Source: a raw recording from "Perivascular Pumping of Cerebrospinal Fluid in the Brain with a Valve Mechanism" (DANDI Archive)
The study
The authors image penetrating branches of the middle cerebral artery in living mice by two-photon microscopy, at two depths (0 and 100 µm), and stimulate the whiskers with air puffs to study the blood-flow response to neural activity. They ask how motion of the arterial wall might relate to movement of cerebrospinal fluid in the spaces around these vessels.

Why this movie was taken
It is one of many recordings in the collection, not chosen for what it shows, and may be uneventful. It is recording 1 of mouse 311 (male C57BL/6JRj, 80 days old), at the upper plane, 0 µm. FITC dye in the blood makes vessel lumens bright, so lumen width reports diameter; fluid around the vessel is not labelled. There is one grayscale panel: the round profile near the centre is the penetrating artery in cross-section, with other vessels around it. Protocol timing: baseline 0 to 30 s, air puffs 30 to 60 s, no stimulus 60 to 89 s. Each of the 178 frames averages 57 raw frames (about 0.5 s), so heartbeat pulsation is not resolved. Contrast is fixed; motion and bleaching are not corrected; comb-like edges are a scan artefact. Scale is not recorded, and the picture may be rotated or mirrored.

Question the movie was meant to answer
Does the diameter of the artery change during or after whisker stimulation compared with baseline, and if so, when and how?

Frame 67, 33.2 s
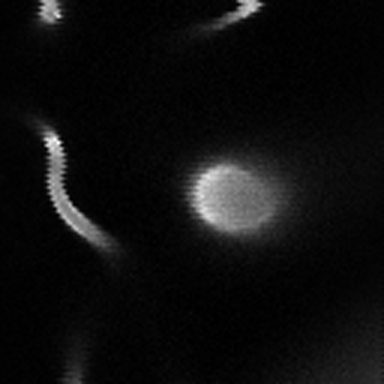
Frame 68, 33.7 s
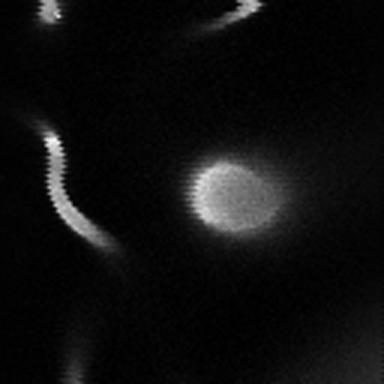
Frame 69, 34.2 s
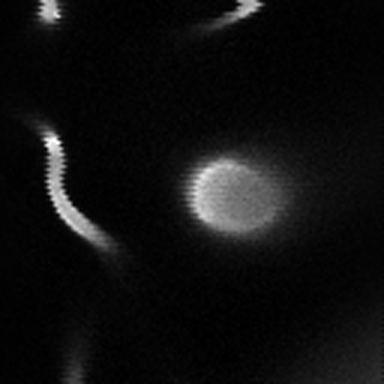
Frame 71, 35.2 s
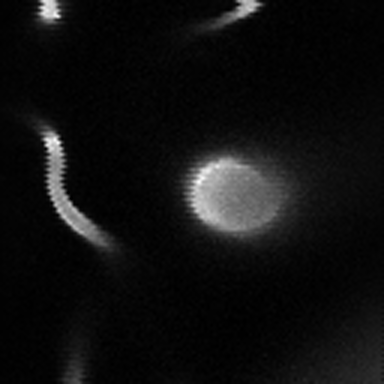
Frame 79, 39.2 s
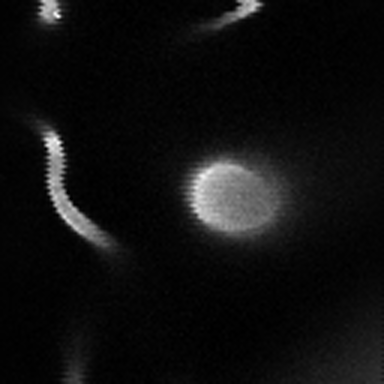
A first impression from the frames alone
The artery widens mostly toward one side, so its centre shifts reversibly with each dilation. Seen: at all three crests the upper margin moves out strongly and the lower margin hardly moves, with the two flanks between, and the centre returns as the lumen narrows. The nearby narrow vessel does not follow. The summary reports the opposite image margin leading in a recording where the field appears turned by about 180 degrees, which argues for an anatomical cause. Inference: the wall may expand into a wider fluid space on one side and be braced by tissue or attachments on the other. If so, one sector of the perivascular space would take most of the displaced volume, which bears on the study's question. A tilted artery or a bend toward a pial feeder could give the same picture.

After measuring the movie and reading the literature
Brain artery widens mostly toward one side
In one mouse, a small artery entering the brain widened unevenly in all five dilations recorded at the surface: one side of its wall moved several times as far as the opposite side, and the vessel's centre slid sideways and back, for reasons not yet tested.

What the movie cannot show comes first. There is no z-stack and no label for wall, fluid or tissue, so why the artery widens unevenly is untested.

What is seen is clear. A penetrating artery is usually pictured as a tube that widens equally all round. Here, in 3 of 3 dilations after whisker stimulation, the upper margin moved out 10-12 px, the lower 2-2.5 px and the flanks about 6 px, on a 37 px radius. The centre slid about 4 px and returned. Two edge definitions agree, and an artificial, even dilation of the same image gives a dipole of 0.12 against 0.68 measured. Averaging 57 raw frames cannot create a difference lasting seconds.

A second recording of the same artery, with the field turned 180 degrees (match 0.991), shows it in 2 of 2 events, and the moving side turned with the anatomy. So for this one artery, 5 of 5 events, the cause is not fixed to the scanner.

Beyond it the evidence is looser. Two other mice at 0 µm show one-sided events, 2 of 2 and 4 of 5; the fifth points elsewhere. Mouse 311 at 100 µm shows 2 of 2, mouse 309 at 100 µm 0 of 2 above its control. Those three one-sided movies all shift toward image left, and registration reduces the effect in two of them, so shared motion may contribute.

The first reader said the neighbouring vessel does not follow. It does, by about 0.9 px; such outward tissue motion is known (PMC7441569).

Simple tilt with axial motion predicts a slide along the tilt, yet the section is elongated at 165 degrees, its halo lies at 8, and its centre moves at about 95. However, out-of-focus vessels brighten with dilation, so axial motion probably occurs and a curved vessel is possible. In mouse 309 tilt fits well. Movement away from a feeder fits only 1 of 3 mice.

A wider fluid space on the moving side is possible but unmeasured. Vessels on the moving side moved more than on the still side in two recordings, weakly against it, but an evenly dilating movie shows a similar difference, so that test decides nothing. Unequal mechanical constraint is my preferred inference, at about 50%.

The nearest paper opened, PMC7441569, corrected motion to the arteriole centre, which would hide this. Eccentric spaces are known (PMC6585017). One-sided wall motion was not found in print, but the source paper could not be opened. The measurement is solid for one artery; its meaning is open.

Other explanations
(1) Tilt or curvature plus axial motion, about 25%. For: out-of-focus vessels brighten with dilation in both surface recordings of this artery (main: lower-left +27%, corner +14%; repeat: +27%, +11%), and the in-focus capillary by about 8-9%, so axial motion or a brightness change is likely present. In mouse 309 the shift lies along the section's long axis (about 52 deg), so tilt is a serious rival there; in mouse 314 a right-edge vessel brightens about 57% with dilation. Against, for the main artery: section elongated at 165 deg, halo at 8 deg, but the centre moves at about 95 deg, 70-87 deg off; both axes grow equally; capillary tails change by only 2-9%. A vessel curved out of that plane is not excluded.
(2) Wider fluid space on the moving side (first reader), about 15%. Untested: no fluid or outer wall label. For: eccentric spaces are described (PMC6585017). Vessels on the moving side move outward more than on the still side in mouse 314 (slope 0.269 vs 0.084) and 311 at 100 µm (0.246 vs 0.098), which is weakly against absorption. But this test is unreliable: a similar left-right difference in tissue motion appears in the evenly dilating movie 567, a rigid shift could mimic it, transmission on the flank of the main artery is only 0.55 of prediction (0.87 in the repeat), mouse 309 disagrees, and the vessel above the moving wall is clipped by the frame edge.
(3) Uneven smooth-muscle relaxation, about 8%, untestable with a lumen dye.
(4) Edge or halo bias, under 2% for the main movie: synthetic control 0.12 against 0.68. In 567 the control itself reaches 0.33-0.36, so 'even' there means only 'not above control'.
(5) Whole-field motion in the main movie, under 2%: about 1 px against a 4 px centre shift; registered dipole still 0.60. In mouse 314 registration lowers it from 0.71 to 0.49, and in 309 from 1.44 to 1.12, so some of the effect there is field motion.

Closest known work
Nearest: PMC7441569 (opened in part), two-photon imaging of penetrating arterioles in awake mice, 21 vessels in 7 mice; tissue moves radially outward with dilation, 20-80% of wall displacement. Same: outward tissue motion with dilation. Different: images were motion-corrected relative to the arteriole centre, which would remove a centre shift, and no comparison of opposite walls was found in the passages read. Left as new: the measured one-sided wall motion and its repeat in the same artery. PMC6585017 (opened in part): eccentric spaces around penetrating arteries, static geometry, no dilation. PMC9107702 (opened in part): dilation-driven flow model with a simple annulus; 'asymmetric' refers to time course. PMC9941497 (opened in part): total space width from line scans; the authors note that opposite edges share rigid tissue motion. PMC11291892, PMC6242982 (opened in part): nothing on one-sided wall motion in the passages returned. PMC12567072 (opened in part): valve modelling, used to identify the source paper.

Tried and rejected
Edge-definition bias in the main movie: rejected by two edge criteria and an even synthetic dilation. First translation control was ill-conditioned (measured mean radius almost constant); repeated correctly in a check. 'Moves away from the feeder': 1 of 3 mice, rejected as a rule. 'Depth abolishes it': 1 of 2 mice, not claimed, and whether planes show the same artery is not recorded. 'Tissue on the free side moves more': not claimed, since the even movie shows a similar difference. 'Tissue transmits all the motion': withdrawn (main 0.55). Averaging: each frame is the mean of 57 raw frames (about 0.5 s). This can blur heartbeat and fast jitter but cannot make a several-second, 8-9 px difference between margins; enlargement and gamma cannot either, and gamma was undone before measuring. Only two 90-s recordings of this artery at 0 µm were available; the repeat was offered, not selected for effect. Literature searches found no report of one-sided dilation.

